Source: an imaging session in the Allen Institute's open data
# Visual cortex keeps working when a mouse quits its task, as long as it runs

Thirty-two minutes into an hour of watching for picture changes, this mouse gave up. It ignored 43 changes in a row, and eight minutes later it went back to work. Its primary visual cortex (V1) followed its running more than its interest in the task. Whenever the mouse was running, V1 neurons answered the pictures about as strongly as before and still marked the changes. Standing still, by contrast, halved their responses and erased much of the change signal.

The recording covers 3,419 neurons of all types in the upper part of one narrow column, so it also shows how the work is divided by depth. Cells near the middle of the imaged range respond early and adapt least. Cells near the surface favour change. About one cell in eight grows more active when a picture fails to appear. These cells start to climb before anything is missing, and their activity depends on the last picture without reproducing it.

## The circuit and the experiment

In the textbook account, signals from the thalamus enter V1 mainly in layer 4 and the bottom of layer 3. They pass up to layer 2/3, which sends them on to other cortical areas. Layer 1, at the surface, holds a thin scatter of inhibitory neurons among axons arriving from the rest of the brain.

The mouse was a six-month-old female whose neurons, excitatory and inhibitory alike, made the calcium indicator jGCaMP8s in a form confined to the cell body. Eight planes, each 400 µm square, were imaged about 11 times a second at recorded depths from 36 to 262 µm. They had been aimed at 40 to 320 µm, so absolute depths are uncertain, and "deep" here means only the lower of these planes. The top plane, with only 81 cells, looks like layer 1. The others held 371 to 540 cells each. Neither cell types nor layer borders were identified. Activity is given as the percentage change in fluorescence (ΔF/F), an indirect measure of firing.

The session came from a late stage of training, so the eight natural images were presumably familiar. One image flashed for 250 ms every 750 ms, with grey in between, until another replaced it. Licking at the change earned water. There were 202 changes, and 184 flashes were left out without warning. Five minutes of grey screen came before and after the task, and ten showings of a 30-second film closed the session. Outside its lapse, the mouse caught 68% of changes and licked at 13% of comparable repeats. It ran for most of the hour.

All measurements below come from this one session. Findings from other work are marked as such.

## Responses follow running and survive a lapse

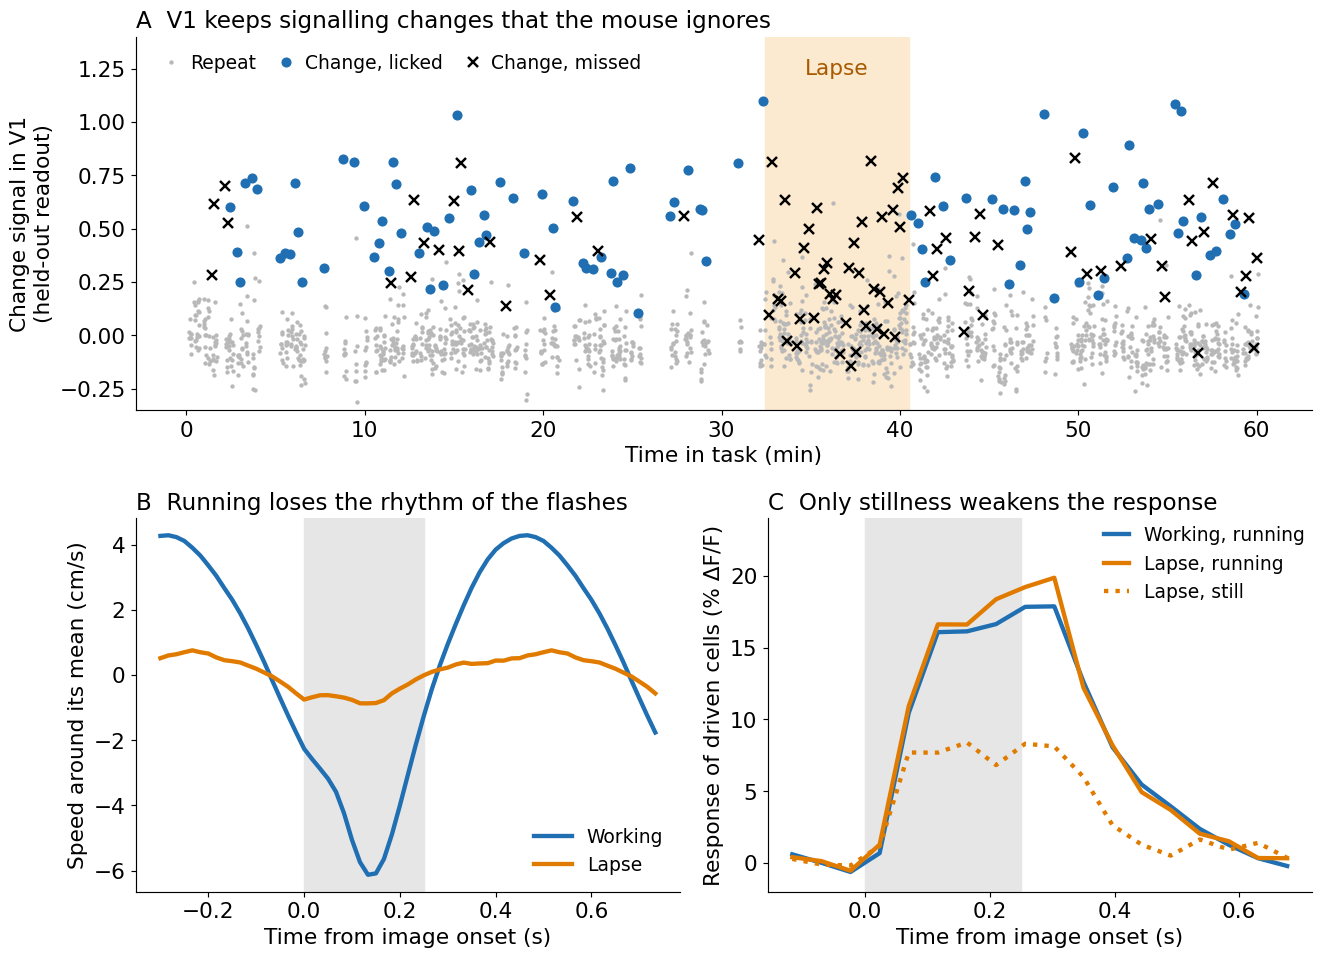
The lapse showed in the legs as well as the tongue. While working, the mouse ran in time with the display, slowing ahead of each flash and speeding up afterwards, a swing of 10 cm/s. During the lapse it stood still for about 40% of the time. It ran in bouts for the rest, but the swing shrank to 1.6 cm/s (panel B; grey bands mark images).

During those bouts, V1 did not follow the withdrawal. With the mouse running, image-driven cells responded 1.08 times as strongly during the lapse as during work (95% interval 1.03–1.13). Their response to changes was 0.94 times that on rewarded trials (0.86–1.03). A readout of the population's first 250 ms, trained only on the working periods, named the image on 97% of flashes in the lapse. It also flagged 19 of the 21 ignored changes that came during running, while wrongly flagging 8% of repeats. During work it flagged 96% of changes and 5% of repeats. Panel A shows this change signal across the hour. Most of the lowest crosses in the lapse are changes that found the mouse still.

Stillness mattered far more. Within the lapse, responses in the stationary mouse were 0.48 of those during running (0.42–0.54; panel C). The readout caught only 7 of the 18 changes that came when the mouse was nearly still. Stillness halved responses in upper, middle and deep planes alike. It left 68% of the first 120 ms of the response but only 39% of the later, sustained part. Running acted almost as a switch, since responses barely grew above 10 to 20 cm/s.

Other work has shown that locomotion shifts V1 neurons from transient to sustained firing (Horrocks and colleagues, 2024). The usual explanation is that neuromodulators released during movement depolarise the circuit and alter its inhibition. Pupil size was not available here, so movement cannot be separated from the arousal that goes with it. But in this one lapse, whatever raised the gain of these cells did not depend on taking part in the task.

Ordinary misses mostly tell the same story. V1 flagged 45 of the 50 changes that the mouse missed while working. Its change signal was somewhat weaker on misses than on hits, but that difference was no longer reliable among changes to the same image. One result points the other way: repeats that drew a mistaken lick looked slightly more like changes than other repeats did. V1 may nudge the decision, or merely reflect the coming movement. Most failures probably arose beyond this patch of cortex.

## Deeper cells are more often driven and more often suppressed

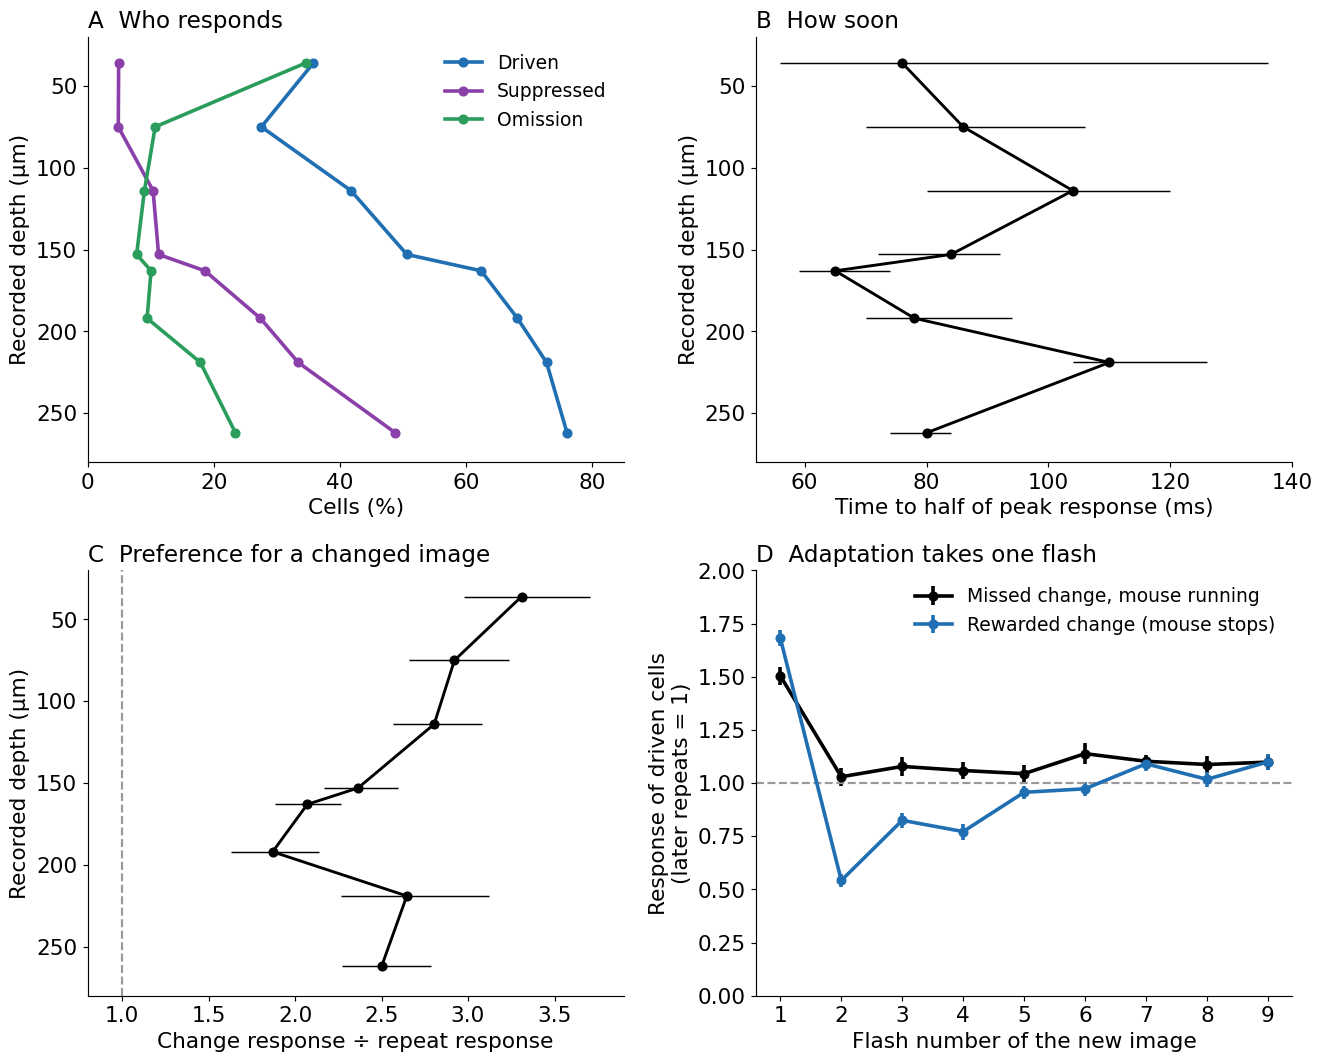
At least one repeated image reliably raised the activity of 57% of cells by 5% ΔF/F or more. Two thirds of these driven cells answered only one or two of the eight images. Their share climbed from 28% at 75 µm to 76% at 262 µm (panel A). A similar rise with depth has been reported for gratings (O'Herron and colleagues, 2020). Many of the remaining cells may need other pictures, or motion: at least two thirds of them responded reliably to the film.

Suppression had a steeper gradient. At least one image lowered activity by the same margin in 21% of cells, ranging from 5% in the top two planes to 49% in the deepest. A suppressing image cut a cell's estimated firing by about 70% from its level just before the flash. More than half of the suppressed cells were driven by some other image, so suppression is part of their selectivity. Both gradients held among cells with similar recording noise, and after stricter removal of light from surrounding tissue.

The likely reason is that deep cells have more activity to lose. On a blank screen, estimated firing in the two deepest planes was about two and a half times that at 75 µm. Suppressed cells exceeded other cells by a similar factor. A flash that recruits widespread inhibition would carve a visible dip in such cells and leave no trace in silent ones. Superficial cells may be inhibited just as strongly, but only active cells can signal an image by falling quiet.

Timing did not follow a smooth gradient (panel B). Strongly driven cells reached half their peak at a median of 65 ms at 163 µm, against 104 ms at 114 µm and 110 ms at 219 µm, where more cells kept building through the flash. The other planes lay in between, including the deepest, which had larger cell bodies, at 80 ms. The middle band at 163 to 192 µm contains the fastest plane and, by a small margin, the smallest cell bodies. It may be a zone that receives thalamic input, although its recorded depth is shallower than expected for layer 4. That assignment is a guess.

## One flash adapts the circuit, most strongly near the surface

Averaged over all cells, suppressed ones included, a changed image evoked 2.4 times the response to the same image once it had been repeated. Among cells that the image clearly excited, the ratio was 1.8. One cell in five reliably preferred the change, and fewer than one in a hundred preferred the repeat.

This preference was weakest in the middle band, with an all-cell ratio of 1.9 at 192 µm and 2.1 at 163 µm (panel C). It grew towards the surface, to 2.9 at 75 µm and 3.3 in the top plane, and it rose again to about 2.6 in the two deepest planes. Much the same profile appeared on missed changes, so licking and reward did not create it. At 192 µm, 15% of strongly responding cells answered their favourite image at least as well when it was repeated as when it was new. At 75 µm none did.

Most of the adaptation happened in one step (panel D). Cells that continue to respond to repeats were at 1.50 times their settled level on the first flash and 1.03 on the second, in trials where the mouse kept running and got no reward. Calcium left from the first flash exaggerates that drop. Allowing for it, the second flash was nearer 1.2, and the response settled by the fourth or fifth. Twenty or more repeats took off only another 8%. Recovery was also quick: a single omitted flash restored the response to 1.28.

After a reward, the second flash evoked just 0.54 of the settled response. This looks like deeper adaptation, but the mouse had stopped to drink. Unrewarded stops lowered responses to between 0.69 and 0.86, so stopping explains part of the dip. The remainder may belong to drinking, reward or the same leftover calcium.

Modelling of this task has shown that synapses which weaken with use can supply the memory needed to detect a change (Hu and colleagues, 2021). The depth profile fits that idea if each relay adds some depression of its own. The presumed input band would then report mainly what is on the screen, and cells further along would increasingly report what is new. Inhibition that builds up against the repeated image could produce the same pattern.

## Omission cells are already rising before anything is missing

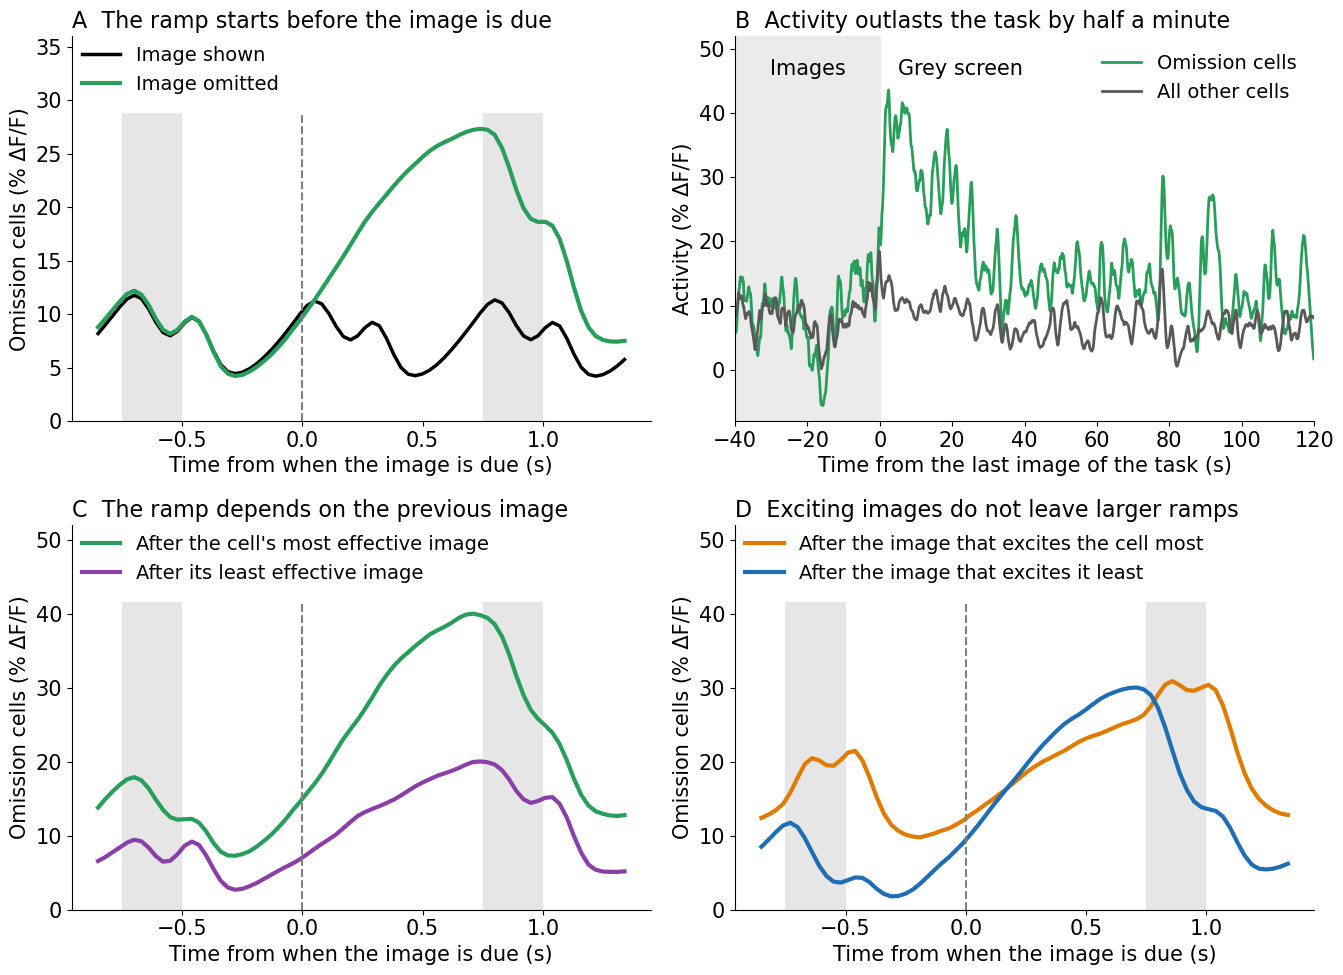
When a flash was left out, 436 cells (13%) became reliably more active than in an ordinary gap, by 19% ΔF/F on average. About two thirds of them were also driven by at least one image. These omission cells were concentrated at both ends of the imaged range. They made up 35% of the presumed layer 1, 8 to 11% of the planes from 75 to 192 µm, and 23% of the deepest plane.

Their timing argues against a signal triggered by surprise. Their activity began to climb about 250 ms after every image ended, a quarter of a second before the next was due (panel A). In 83% of them it was already rising before an omission could have been noticed. A normal flash cut the climb short. An omission let it continue, only slightly steeper at first and then more slowly, until the next picture arrived.

The ramp did not seem to depend on the mouse's interest in the task. It reached 19% ΔF/F over the 17 omissions of the lapse, the same as over the whole session. It persisted at 15% when the mouse stood still, and it did not shrink over the hour.

The end of the task provided one very long omission (panel B). Within three seconds, while the mouse was standing still, these cells rose from about 10% to 41% ΔF/F. They were still at 28% between 10 and 20 seconds later. After about half a minute they had settled near 13%, against an average of about 9% during the task. Other cells rose much less. A steady grey screen thus seems a weak stimulus for omission cells, whereas grey that follows pictures is a strong one. This happened only once, and the mouse was running again within seconds, so movement or arousal may have prolonged it.

Inhibitory neurons of the VIP class are known to ramp between familiar images and through omissions (Garrett and colleagues, 2020). Electrical recordings have likewise found that visual cortical firing ramps through an omission without a break (Nitzan and Buzsáki, 2025). Some of the superficial cells here are plausibly VIP or other layer 1 interneurons. But VIP cells are only a few percent of cortical neurons, too few to account for nearly a quarter of the deepest plane. Many of the deep omission cells are probably excitatory.

## The ramp remembers the last picture without reproducing it

The height of a cell's ramp depended on which image had been flashing (panel C). After its most effective image, an omission cell reached 38% ΔF/F, against 24% after the others and 18% after its least effective one. These values come from trials other than those used to rank the images. Together, the omission cells identified the missing image on 61% of omissions, where chance is 12.5%. They did so about a second after the picture had left the screen.

If the cells were filling in the expected picture, they should ramp most for the images that excite them. They did not. The image that excited a cell most when it appeared as a change was followed by its highest ramp in only 14% of cells, about what chance would give. There was even a slight reversal (panel D). Cells reached 24% ΔF/F after their most exciting image and 28% after their least exciting one. A readout trained on these cells' estimated firing to real images named the missing one only 20% of the time, or 29% using all cells. Readouts of fluorescence can do better, but they may draw on calcium left from earlier activity.

A rebound is one explanation. A picture holds certain cells down while the pathways that inhibit them tire, and those cells overshoot when it goes, much as in an afterimage. The half-minute of activity after the task would be a slower form of the same process. In passive mice, similar ramps in higher visual and parietal areas behave as a recovery from the last stimulus and appear even when its timing is unpredictable (Huang and colleagues, 2026). The evidence here is incomplete, because the reversal is small and only a third of omission cells were measurably suppressed by a repeated image. A learned signal that anticipates the next flash could also contribute, and flashes at a fixed interval cannot tell the two apart.

## Over the hour, the upper planes fade and the lower ones get busier

Between the first and last ten minutes of the task, with the mouse running in both, cells at 75 to 153 µm lost 18% of their response to repeats and 28% of their response to changes. Cells in the two deepest planes kept their response to repeats (ratio 1.01) and showed no reliable loss for changes (0.93). The size of the loss depends on how slow changes in brightness are discounted, but the gap between depths does not. Superficial cells thus adapt strongly within a second and also habituate over an hour. The same synapses might carry both forms of weakening, although the deepest planes adapted quickly without fading.

Activity in the gaps between images moved the other way. At 192 to 262 µm it was about 40% higher after the lapse than before it, at comparable running speeds, and about four in five cells shared the rise. The top two planes hardly changed. Part of the increase arrived as the lapse began and did not reverse when the mouse resumed work, but a steady climb describes the hour almost as well as a step.

Declining thirst or arousal might release the deep cells in this way, though that is a guess. The whole image also brightened by 10 to 25%, which may inflate the rise. But the top planes brightened nearly as much, and the focus ended within 2 µm of where it began. During running, deep cells were also more active on the grey screen after the task than on the one before it, when the tissue was about equally bright.

## Activity on a blank screen bears only a faint mark of the pictures

The column was about as active on a grey screen as during the task, so the images mainly changed which cells fired and when. Running without pictures was not generally excitatory. It went with higher activity in 12% of cells and lower activity in 28%. Omission cells leaned the other way, with 34% more active during running and 22% less.

Spontaneous fluctuations had little in common with the image responses. The seven population patterns that distinguish the eight images held 0.9% of the spontaneous variance, against 0.5% for shuffled patterns and 7% for the seven strongest spontaneous ones. With running and shared fluctuations set aside, cells that preferred the same image had a mean correlation of 0.003, against 0.0002 for cells that preferred different images. The excess is tiny but exceeded every shuffle, and it was present before the day's first picture.

Omission cells were more tightly linked, with a mean correlation of 0.013, even though the pairs compared lay in different planes. They probably share an input that fluctuates with the animal's state. The patterns that tell pictures apart, meanwhile, lie largely outside the circuit's main spontaneous fluctuations, as almost any pattern would among so many cells. That separation may be one reason the identity of the picture stayed readable through running, stillness and eight minutes away from the task.

